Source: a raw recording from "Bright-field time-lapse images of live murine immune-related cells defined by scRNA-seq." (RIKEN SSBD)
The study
The depositors filmed single live mouse cells, then isolated each with an automated cell picker and profiled it by single-cell RNA sequencing, which gave its type. One set covers three cell lines (T cell, leukemia, hematopoietic progenitor); the other covers primary blood CD4+ T, CD8+ T and B cells.

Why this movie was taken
It is one of many recordings in a collection pairing each cell's label-free images with its sequencing-defined type, and was not chosen for any event. This cell was assigned to the leukemia line; the lines were apparently imaged as a mixture (inferred from the file name). No treatment, stimulus or control is recorded; medium, temperature and substrate are unknown. Single panel, greyscale transmitted light, one focal plane, 20x objective, Nikon Ti2-E. There is no marker: brightness is optical contrast and depends on focus. 30 frames, 1 min apart, 0 to 29 min, none dropped or averaged. The field is a 32 x 32 µm crop, enlarged 4x from 100 x 100 px (0.08 µm per pixel as shown), with fixed contrast. The crop appears re-centred on the cell in each frame (inferred), so travel cannot be measured. No structure is labelled.

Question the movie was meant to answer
What do the shape, outline and internal bright-field texture of this cell look like over 29 min, and do they change?

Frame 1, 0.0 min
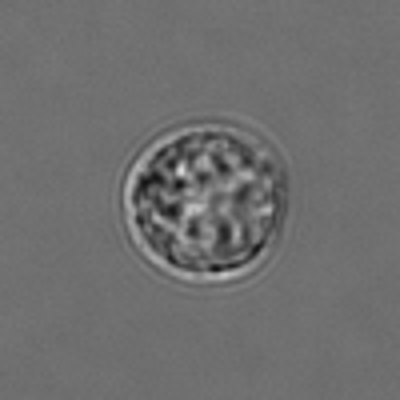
This leukemia cell is resting as a near-perfect sphere about 12 µm across, with no clear bleb, uropod or cleavage furrow. Blood-lineage cells in suspension typically round up this way: a thin actomyosin cortex beneath the plasma membrane pulls inward against the pressure of the cytoplasm, and with little adhesion to spread the cell, tension minimises its surface. The lower and left margin is smooth and sharply haloed, which fits an intact membrane under tension. The right and upper-right margin is fainter and slightly uneven, through a low surface irregularity, a tilted edge or uneven illumination; one focal plane cannot tell these apart or rule out protrusions above or below.

Inside, the cytoplasm and nucleus are packed with material that bends light differently, so the cell looks coarsely mottled almost to its edge. Mitochondria, vesicles, lipid droplets, chromatin and nucleoli could all contribute, and nothing here assigns any grain to one of them. Leukemic blasts generally have a large nucleus and scant cytoplasm, so much of the texture probably comes from the nucleus or the organelles overlying it, but no nuclear envelope can be traced. No aligned chromosome plate is evident, so roundness alone does not indicate mitosis.

The recording asks whether this unstimulated cell holds its shape while its contents rearrange, or whether it polarises, blebs, divides or dies within 29 min.

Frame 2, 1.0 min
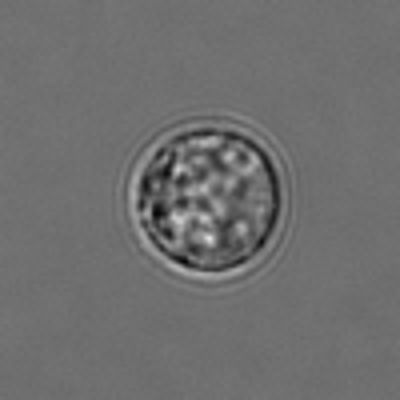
The leukemia cell keeps its size and round form while the material inside it is only partly rearranged within a minute. Much of the mottled pattern still matches that of 0 min once the small shift of the cell is allowed for, well above chance, so a large roll is unlikely; the rest has changed through local organelle movement, slight tilt or a small shift through the focal plane. Motor-driven transport and stirring by the active cytoskeleton commonly move organelles a micrometre or more in a minute, but none can be followed singly here.

Coarse, high-contrast grains now gather toward one side, leaving a smoother zone against the opposite margin. That could be part of the nucleus or organelle-poor cytoplasm; no envelope shows which.

The margin beside this smoother zone, faint and slightly uneven at 0 min, is now a sharp, continuous arc. A small surface irregularity may have been drawn in by cortical tension, but tilt or refocusing would look the same. No bleb or furrow appears.

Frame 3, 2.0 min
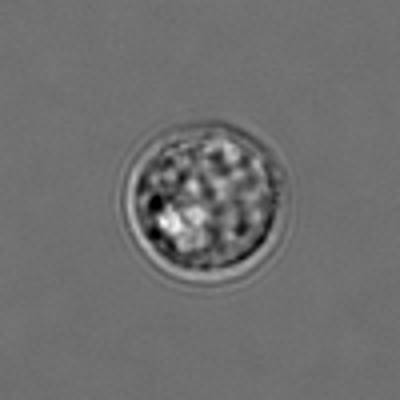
The leukemia cell's surface is no longer uniform. Along the upper and upper-right margin, the sharp arc of a minute ago has become a faint, slightly outward-bowed contour with a pale, grain-poor strip beneath it, and the adjoining edge looks beaded. The opposite margin stays smooth. A shallow bleb or low ruffle could do this: where the cortex loosens or new actin pushes the membrane, fluid cytoplasm can enter before organelles follow. The bulge is under about a micrometre, however, so a tilt or focus shift remains possible. An uneven edge also appeared at 0 min, so the smooth arc at 1 min may have been only a brief state.

Inside, the strongest-contrast material remains on the same side, where two dark bodies sit roughly where a similar pair lay before, now beside brighter patches. If they are the same bodies, a large whole-cell roll is less likely than local organelle movement. Grains also now occupy the formerly smooth zone, so it was probably not a fixed compartment.

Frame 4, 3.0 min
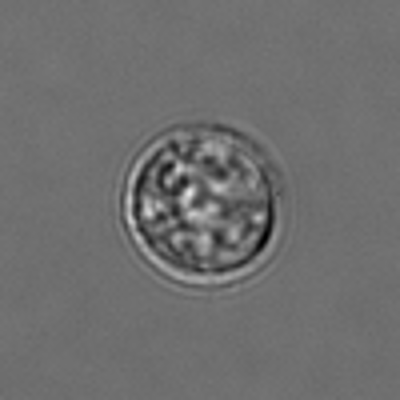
The leukemia cell keeps a thin, grain-poor crescent along its upper-right side for a second minute, while its overall size and roundness hold. A dark inner arc now borders much of that crescent, with a faint outer contour beyond it, and the beading has largely smoothed apart from a speck at the right edge. A broad, shallow bleb or ruffle that organelles have not entered would fit. Blebs in other cells often retract within a minute or two, so its persistence neither confirms nor excludes one, and a tilted cell with part of its edge out of focus could look similar.

The contents have rearranged again: the two dark bodies and their bright neighbours are no longer recognisable, and strong contrast is spread more evenly, with a curved dark structure near the upper-left margin. This weakens the earlier argument against whole-cell rolling. Organelle transport, rolling or a focus shift could each contribute. The cell shows no furrow, elongation or shrinkage.

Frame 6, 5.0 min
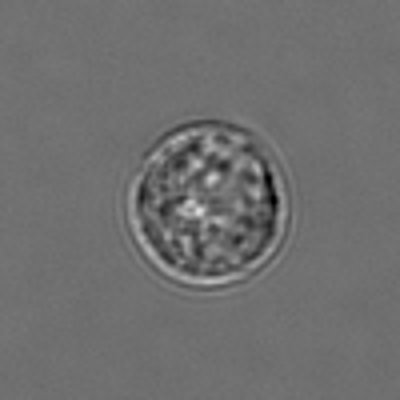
The leukemia cell's surface appears to relax on one side and then bulge on another. By 4 min the crescent of the earlier frames has gone, leaving an almost continuous rim. A minute later a shallow, low-contrast bulge spans the top and upper-left margin, ending in a small step against the steeper left edge. Cortical actomyosin could be retracting one bleb or ruffle while a neighbouring patch yields or pushes outward. The new strip contains fine beads, so it is not simply organelle-free fluid.

A tiny speck stays just outside the right margin from 3 to 4 min as the crescent disappears; if it is attached, large in-plane rotation is unlikely over that minute. Tilt remains possible, since the bulge's reversed edge contrast suggests membrane at another height.

Inside, the coarse clumps look finer by 5 min around a compact bright cluster left of centre, yet most of the pattern still matches from 3 to 4 and from 4 to 5 min, well above chance. The contents have therefore largely stayed put, and a small focus change explains the finer look better than a general redistribution of organelles. The cell stays about the same size and remains undivided.

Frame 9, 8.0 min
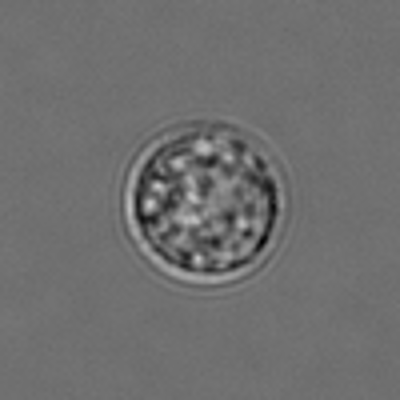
The leukemia cell's upper edge keeps changing in appearance, and its outline looks rounder by 8 min. The beaded bulge of 5 min gives way at 6 min to a faint, irregular edge with grains reaching it; a low contour and pale strip return at 7 min; by 8 min the upper-left margin is smooth and only the top to upper-right edge stays weak. Local loosening and re-tightening of cortical actomyosin, or small ruffles, could explain this.

A constant optical asymmetry is now a strong rival. In every frame so far the halo is brightest around the lower left and the opposite edge is weak, and another leukemia cell from the same plate also carries a steady bright-to-dark axis across its rim, in a different direction, while its protrusions move from site to site. The recurring weak upper edge is therefore poor evidence, by itself, for a specialised active sector. A speck near its earlier site at the right edge at 6 and 7 min makes a large in-plane roll less likely.

Inside, the pattern changes most from 5 to 6 min, when the bright cluster disperses or leaves focus, but is largely kept from 7 to 8 min, so turnover is uneven. Size holds and no furrow forms, so neither division nor the sustained blebbing typical of apoptosis is evident.

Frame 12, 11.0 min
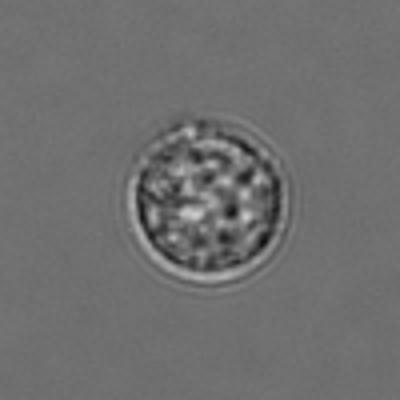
The leukemia cell pushes out a distinct protrusion and loses it within two minutes. At 9 min its top carries only a low, smooth cap. At 10 min a faint, grain-free lobe, roughly 4 µm wide, stands about 1.5 µm beyond the upper-left margin. By 11 min the lobe is gone, leaving a ragged edge with a bright speck at the site. A bleb fits: membrane lifts off the cortex, fluid enters ahead of organelles, and new actomyosin pulls it back. In other cells blebs expand for about 10-30 s and retract over 1-2 min (PMC4632591), close to the timing here. A thin actin-driven ruffle seen edge-on is also possible. Unlike the weak caps before it, this lobe stands clear of the round outline, so focus or tilt alone poorly explains it.

Deeper inside, the texture is at its steadiest: most of the pattern matches from minute to minute between 8 and 11 min, and a dark body right of centre recurs in much the same place at 9, 10 and 11 min. The lobe therefore came and went without the cell rolling. One brief protrusion does not indicate apoptosis or directed polarisation.

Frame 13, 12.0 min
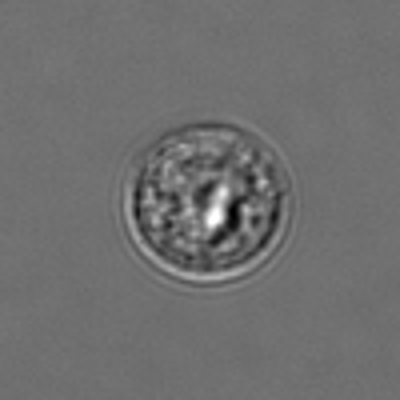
The leukemia cell restores a continuous contour where its lobe collapsed, while a large, strongly refracting structure appears near its centre. The ragged upper-left edge and bright speck are gone, replaced by a smooth, low-contrast cap across the top; cortex rebuilt beneath the retracted membrane could do this. The upper-right margin now bows slightly and ends in a small step at the right edge, perhaps another shallow bleb.

The central structure is a bright, slanted body about 3.5 µm long and 1 µm wide between dark bands, against finer grains. It could lie on the cell rather than in it: a ruffle or crumpled bleb on the upper or lower face would be seen face-on here, and in another leukemia cell from the same plate similar bright-dark bodies appear just inside the rim where protrusions stand. Clustered organelles, a vacuole or a fold in the nucleus could also bend light this way. The right-hand dark band overlaps the site of the recurring dark body, which favours an internal contribution. A chromosome plate is an unlikely reading: the body is short, and nothing shows a cleared spindle region around it. Size holds and no furrow forms.

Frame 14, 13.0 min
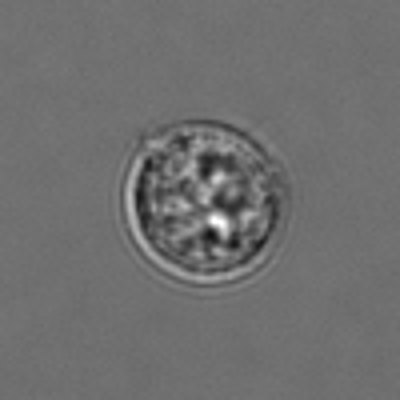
The leukemia cell redraws the boundary of its active surface sector. The low cap now runs as a crisp arc from the top into the upper right, where the margin bowed faintly a minute ago, and it ends in a ragged patch at the right edge. On the upper left, the steep rim reaches higher than before and meets the cap at a small notch with a pale spur, near the site of the 10 min lobe. Cortical actomyosin could be tightening at the two ends while the membrane between stays slightly lifted, but slight rocking would also shift these junctions.

Inside, the elongated bright body is replaced by a compact, curved one near the site of its lower end and a weaker spot above, with the flanking dark bands rearranged. Clustered organelles may have separated, or a single structure tilted through focus. The loss of its linear form within a minute further weakens the chromosome-plate reading. Size holds and no furrow forms.

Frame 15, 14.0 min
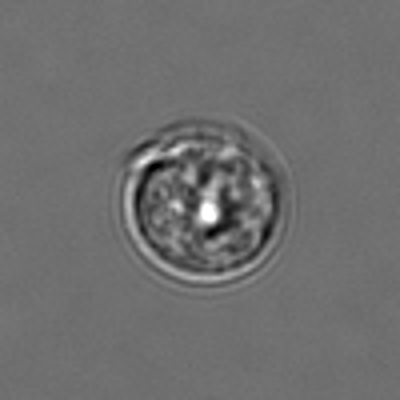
The leukemia cell raises a thick, folded shoulder on its upper left, where the notch and spur lay a minute ago. A bright band bordered by dark lines, about 4 µm long, now stands up to about 1 µm beyond the round outline. A ruffle or a crumpling bleb, its membrane folded as cortical actomyosin gathers it, fits this better than tilt, because the outline itself is displaced. Toward the right, a grain-poor cap persists over the top, while the crisp upper-right arc and the ragged patch at its end have gone; that part is a matter of edge contrast and may be optical.

Inside, a bright, round body about 1.5 µm across lies roughly 1.5 µm from the earlier curved one, with a dark band beneath it. If they are the same structure, the cell has not rolled far. A vacuole, lipid droplet or organelle cluster could focus light like this, and so could a second fold on the upper or lower face. Its greater brightness may reflect only a change in height. The cell remains undivided.

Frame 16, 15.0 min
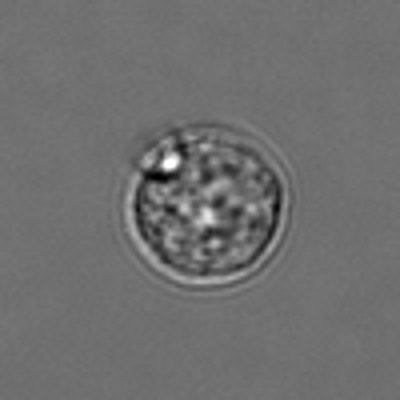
The leukemia cell's upper-left shoulder gives way to a compact, strongly refracting knot, while the high cap flattens into a thin strip from the top to the upper right. A bright body about 1.5 µm across now sits just inside the margin with a dark band beneath it, and small pale folds with a ragged edge lie outside it. Because the shoulder already stood at this site, actomyosin is probably gathering the same loose membrane and cortex into a pleat as a bleb or ruffle collapses; a vacuole or organelle cluster near the surface would look similar.

The central bright body could have travelled here, about 5 µm in a minute, or been carried by a roll. However, a weaker bright spot remains close to its old position, and much of the surrounding texture is kept, so it more likely lost focus or dispersed while a separate structure formed. The knot's bright-dark pairing matches that of the central bodies of 12 to 14 min, which supports the idea that those were surface folds seen face-on rather than organelles, without proving it. Size holds, and the lower margin stays smooth.

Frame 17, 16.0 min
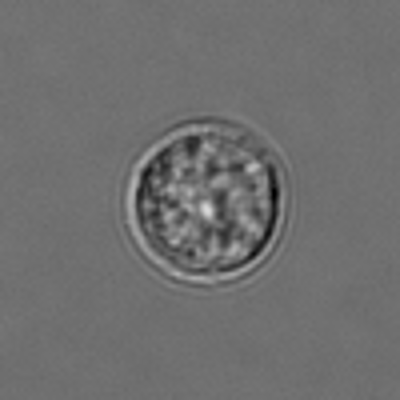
The leukemia cell smooths out its upper-left surface within a minute: the knot, its dark base and the pale folds are gone, leaving a continuous rim with only a slight angle at the former shoulder. Several internal landmarks meanwhile stay within about 1 µm, notably the central bright spot, the pale oblong patch above it and the dark material between. A large roll is therefore unlikely, and the loss is probably local. A transient membrane pleat, flattened as cortical actomyosin regained even tension, fits better than a lasting vacuole, though an organelle cluster could have dispersed or left focus.

The weak edge now lies at the upper right, where a grain-poor strip ends at an abrupt step above the darkened right rim. This may be another shallow bleb or ruffle, or slight tilt.

The central spot's persistence weakens the suggestion that it was a passing surface fold; it could be an internal structure, or light focused by the round cell itself.

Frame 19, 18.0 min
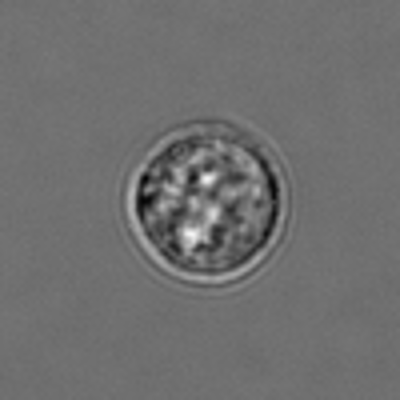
The leukemia cell's cortex seems to slacken and tighten in turn, with the upper surface still the main site. By 17 min the step at the upper right has mostly healed into a rim, while a small notch and pale spur reappear at the upper left. A minute later both join a smooth, grain-poor cap over the top. Another shallow bleb or ruffle would fit, as would slight rocking. The lower-right margin also flattens briefly at 17 min and is round again at 18, so the lower surface is less passive than the smooth halo there suggested.

Inside, the central bright spot stays within about 1 µm through 18 min, but dims as stronger bright bodies appear above it and toward the lower left. The rest of the texture, largely kept from 16 to 17 min, matches little better than chance from 17 to 18 min, so one lasting spot no longer excludes a tilt. The upper body may be the earlier pale patch, now nearer focus; the lower one has no clear precursor. Organelles clustering or moving in height, or folds on a face of the cell, could explain this. Size holds and no furrow forms.

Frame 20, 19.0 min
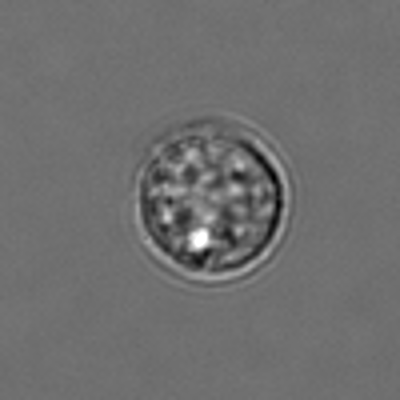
The leukemia cell draws its upper-right surface tight again while its upper-left edge loosens. The weak part of the top cap at the upper right is now a sharp, dark-lined rim. The upper-left margin, smooth a minute ago, becomes faint and ragged, with grains reaching it and a low, pale strip persisting over the top. Local re-tightening and slackening of the actomyosin cortex would explain this, though a slight tilt could also trade edge contrast between the two sides.

Inside, the lower-left bright body sharpens into a compact spot about 1.5 µm across, less than 1 µm from its earlier site, so it is probably the same structure, condensed or nearer focus. A dark patch now lies between it and the lower margin, a pairing that recalls the 15 min knot; here the outer rim stays continuous, so a vacuole or organelle cluster is at least as likely as a membrane pleat. The upper bright body has faded and the central spot is weak but still in place, which argues against a large roll.

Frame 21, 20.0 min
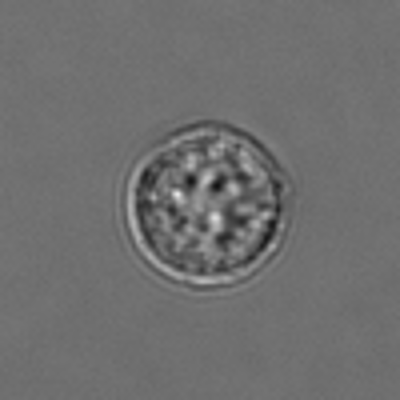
The leukemia cell reverses the pattern of a minute ago: its ragged upper-left edge closes into a continuous, slightly flattened rim, while the tight upper-right rim gives way to a low cap about 1 µm deep, ending in a step and small pale spur at the right edge. The actomyosin cortex may have re-tightened on one side and let membrane lift on the other. However, the cap's outline has reversed edge contrast, and the two sides have now traded twice in two minutes, which makes slight rocking a stronger rival than before. The lower-right margin also becomes slightly angular.

Inside, the bright lower-left body and its dark patch vanish while the central spot brightens within about 1 µm of its old site, arguing against a large roll. That rapid loss makes a lasting vacuole at a fixed height less likely; an organelle cluster dispersing or leaving focus, or a surface pleat flattening, remain possible. Size holds and no furrow forms.

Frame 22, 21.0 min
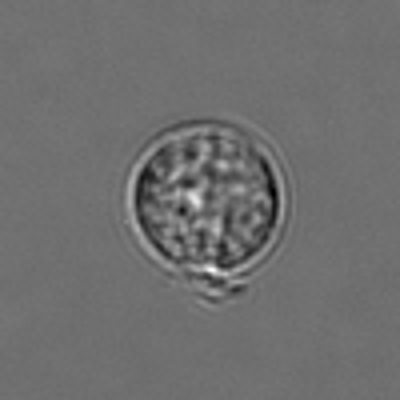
The leukemia cell now throws out a folded protrusion from its lower surface, while the upper-right cap and its step give way to a smooth, dark-lined rim. The new structure is about 5 µm wide and reaches roughly 2 µm beyond the cell body, with a strongly refracting spot at its base and layered dark and bright folds outside. Those folds suggest an actin-driven ruffle or a bleb already crumpling as cortical actomyosin pulls it in, rather than a smooth, fluid-filled lobe like that at 10 min. It stands about 2 µm from where the bright body and dark patch lay beside the lower margin at 19 min, so that pair may have been an early or hidden fold of the same active surface. An adhering fragment cannot be excluded, but another leukemia cell from the same plate throws out similar ragged folds repeatedly, so the cell's own membrane is the likelier source. Rolling could have carried an old fold here; a dark body left of centre holds within about 0.5 µm, arguing against a large turn, although little of the remaining texture can be matched.

Protrusion is thus not confined to the upper surface. Inside, the central spot dims and a bright, slanted body appears nearer the left-hand dark patches, through organelle movement or refocusing. The rest of the cell stays round, so this is neither a furrow nor sustained polarisation yet.

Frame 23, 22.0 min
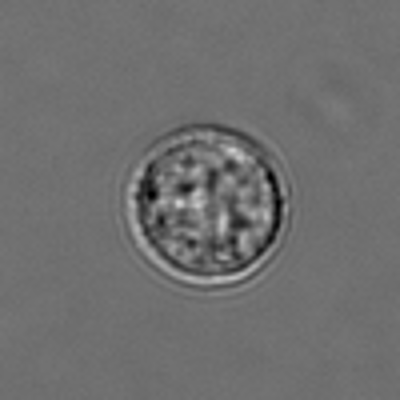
The leukemia cell clears the folded protrusion from its lower surface within a minute, leaving a smooth, continuous rim with no scar or spur. Actomyosin pulling in a crumpled bleb or ruffle would fit. So would a loose fragment drifting off: a faint, out-of-focus streak now lies several micrometres beyond the opposite side, showing that stray material may pass nearby, though nothing links it to the fold.

Meanwhile a shallow cap, about 1.5 µm deep, returns from the upper left to the upper right, over a dark inner arc and a bright patch at its right end. The membrane may have lifted there again, but the cap's dark edge opposite a brightened lower rim would also suit slight tilt.

Inside, the dark body left of centre and the pale central streak hold within about 0.5 µm, so a large roll did not hide the protrusion. The slanted bright body between them becomes two weaker spots, by separation or refocusing. The 21 min fold was therefore brief, not the start of polarisation.

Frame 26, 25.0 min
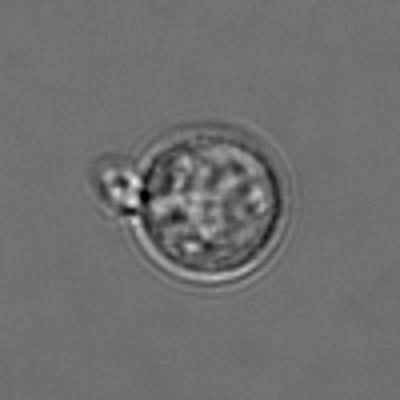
The leukemia cell acquires a large, grainy appendage on its left side between 24 and 25 min, at a margin that was smooth a minute earlier. It reaches about 4 µm out, holds a dark centre ringed by bright patches, and meets the cell at strongly refracting dark points. A bleb filled with cytoplasm and already crumpling, or a folded ruffle, is the likelier reading: another leukemia cell from the same plate repeatedly forms ragged protrusions with similarly dark, refracting bases at changing sites, and loses them within a minute or two. The packed contents and narrow junction would also suit a shed vesicle or cell fragment landing there, and no frame catches the appendage emerging, so that cannot be excluded.

The upper edge also changes: a ragged cap at 23 min becomes a beaded upper-left edge, then a smooth, grain-poor strip. Inside, the texture is well kept from 22 to 24 min and partly kept to 25; the pale central streak recurs at 24 min but is lost by 25. A large roll exposing a hidden appendage is therefore unlikely, though a tilt is possible. The body stays round and about 12 µm wide, although losing so small a volume would barely show.

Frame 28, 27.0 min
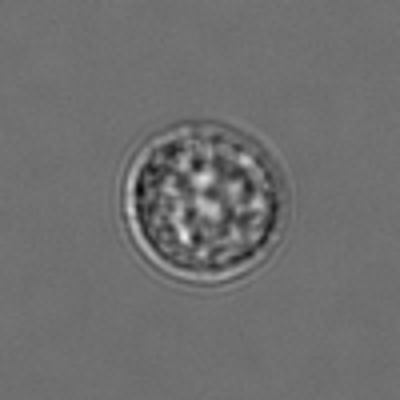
The leukemia cell probably draws its left-hand appendage back in over two minutes. By 26 min the grainy, 4 µm structure is a stub less than 2 µm long, still touching the margin but slightly lower, without the dark points at its junction; by 27 min the rim there is smooth. Stepwise shortening suits actomyosin reeling in a crumpled bleb or ruffle better than a fragment detaching whole, and the pace matches the 1-2 min over which blebs retract in other cells (PMC4632591). The stub's shift of about 1.5 µm leaves another route open, a slight roll carrying an attached fragment out of view, but the texture inside still partly matches from 25 to 26 min without any turn. Uptake cannot be tested here.

The upper margin tightens into a dark arc at 26 min, then weakens again toward the upper right. Inside, finer, paler texture gives way to coarse grains with two bright central bodies, through organelle movement, tilt or a focus change. The body stays round and about 12 µm wide, without lasting polarity or a furrow.

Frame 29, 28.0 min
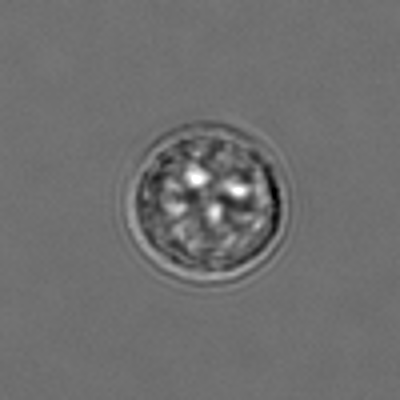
The leukemia cell's weak upper-right margin closes into a continuous rim, leaving a smooth contour all round with only a slight flattening at the right edge. Cortical actomyosin regaining even tension would do this. However, the right edge darkens strongly as the left one pales, so slight tilt could account for part of it. The left-hand appendage has not returned, and its former site stays smooth.

Inside, the two central bright bodies persist within about 0.6 µm of their places and become much brighter, as does a formerly weak patch to their right, while the slanted body at the lower left is lost. That continuity argues against a large roll over this minute. Organelles may have clustered, but several bodies brightening together is more simply a change in height relative to focus. The scattered bodies form no chromosome plate, and the cell remains round, about 12 µm wide and undivided.

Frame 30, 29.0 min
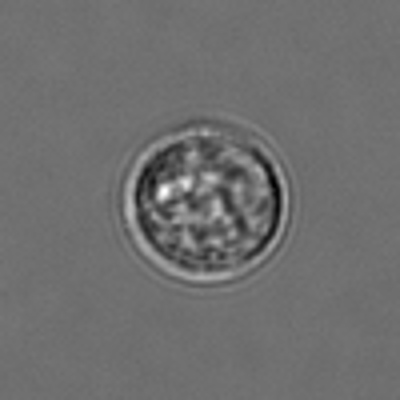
The leukemia cell's upper-right edge weakens again: the rim closed a minute ago becomes a low cap from the top to the upper right, with small beads at its left end. Meanwhile, the flattened right edge rounds into an even arc. Another shallow bleb or ruffle could lift the cap while cortical tension restores the right side. However, the halo has stayed brightest on the lower left and weakest opposite it in essentially every frame, which points to a fixed optical asymmetry behind much of the recurring cap; slight tilt would add the minute-to-minute changes.

Inside, the bright right-hand body is lost and the two central ones dim, the lower staying within about 0.5 µm, as a pale patch on the left brightens. This fits the 28 min reading of height changes relative to focus, though local organelle movement could contribute; the opposite changes on the two sides also suit slight rocking.

The recording ends with the cell round, about 12 µm wide and undivided. Its overall shape held without lasting polarisation or the sustained blebbing expected of apoptosis. The discrete projections that stood clear of the outline are best explained by cytoskeletal activity; how much of the subtler rim and texture change was rocking or focus remains unresolved.

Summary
This leukemia cell stays a sphere about 12 µm wide from 0 to 29 min, as expected of a weakly adherent blood-lineage cell whose actomyosin cortex pulls evenly against cytoplasmic pressure. Brief projections interrupt that shape: a clear lobe at 10 min, gone by 11; a folded shoulder at 14 min that becomes a refractile knot at 15 and is gone by 16; a folded structure below at 21 min, cleared by 22; and a 4 µm grainy appendage at 25 min, reduced to a stub at 26 and gone by 27. Short-lived blebs or ruffles, pulled in by rebuilt cortex, explain these best: blebs elsewhere retract over 1-2 min (PMC4632591), and another leukemia cell from the same plate forms similar projections repeatedly. Low, grain-poor caps over the upper margin also come and go, but a fixed optical asymmetry probably accounts for much of them.

Organelles and nuclear material give a coarse texture that is renewed unevenly. The pattern is well kept over some minutes (7 to 11, 22 to 24 min) and nearly lost over others (2 to 3, 12 to 13, 17 to 18 min), and little resemblance remains after about 10 min. A central spot holds its place to within about 1 µm from 14 to 20 min. The cell neither divides, polarises lastingly nor shows sustained apoptotic blebbing.

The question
The movie answers this partly. Overall shape is clear: the body is round throughout, with no measurable change in width. The outline clearly changes, with projections or folds at 10, 14 to 15, 21 and 25 min that vanish within one or two minutes; the weaker caps, such as those at 3, 20 and 29 min, are ambiguous. Texture also changes, from coarse mottling at 0 min to scattered bright spots at 8 and a bright left-hand patch at 29, but without a steady trend. One focal plane and one-minute sampling cannot fully separate organelle movement from tilt or refocusing, and no organelle can be identified. One cell cannot show what is typical of leukemia cells.

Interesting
1. Brief protrusions appear at separate sites (10, 14 to 15, 21 and 25 min) without lasting polarity. They could reflect intermittent cortical weakening or actin-driven ruffling. I am fairly confident that most are the cell's own, since a same-plate leukemia cell does the same more vigorously. Imaging membrane and F-actin every few seconds would distinguish the two, since a bleb starts without F-actin; myosin II or Arp2/3 inhibition would then test the mechanism.

2. Strongly refracting bright-dark bodies appear suddenly inside the outline (12 to 14 and 19 min) and resemble the knot of 15 min. They may be folds or protrusions on the upper or lower face, seen face-on, so surface activity could be more frequent than the outline shows. My confidence is moderate: similar bodies lie just inside the rim under protrusions in the same-plate cell, but vacuoles or organelle clusters remain possible. Z-stacks with a membrane dye would decide.

3. The upper margin looks weak in nearly every frame. A persistently weak cortical region is possible but unlikely: other cells also carry a steady bright-to-dark axis across the rim, in other directions. Rotating the dish would expose an optical cause; ezrin and myosin reporters would test for a cortical one.

4. The grainy appendage at 25 min shrinks through a stub at 26. It could be a retracting, organelle-containing protrusion or an attached fragment carried out of view. Retraction is favoured, because the texture inside partly matches over that minute without any turn. Fast 3D imaging with membrane and cytoplasmic dyes would show whether it is continuous with the cell.

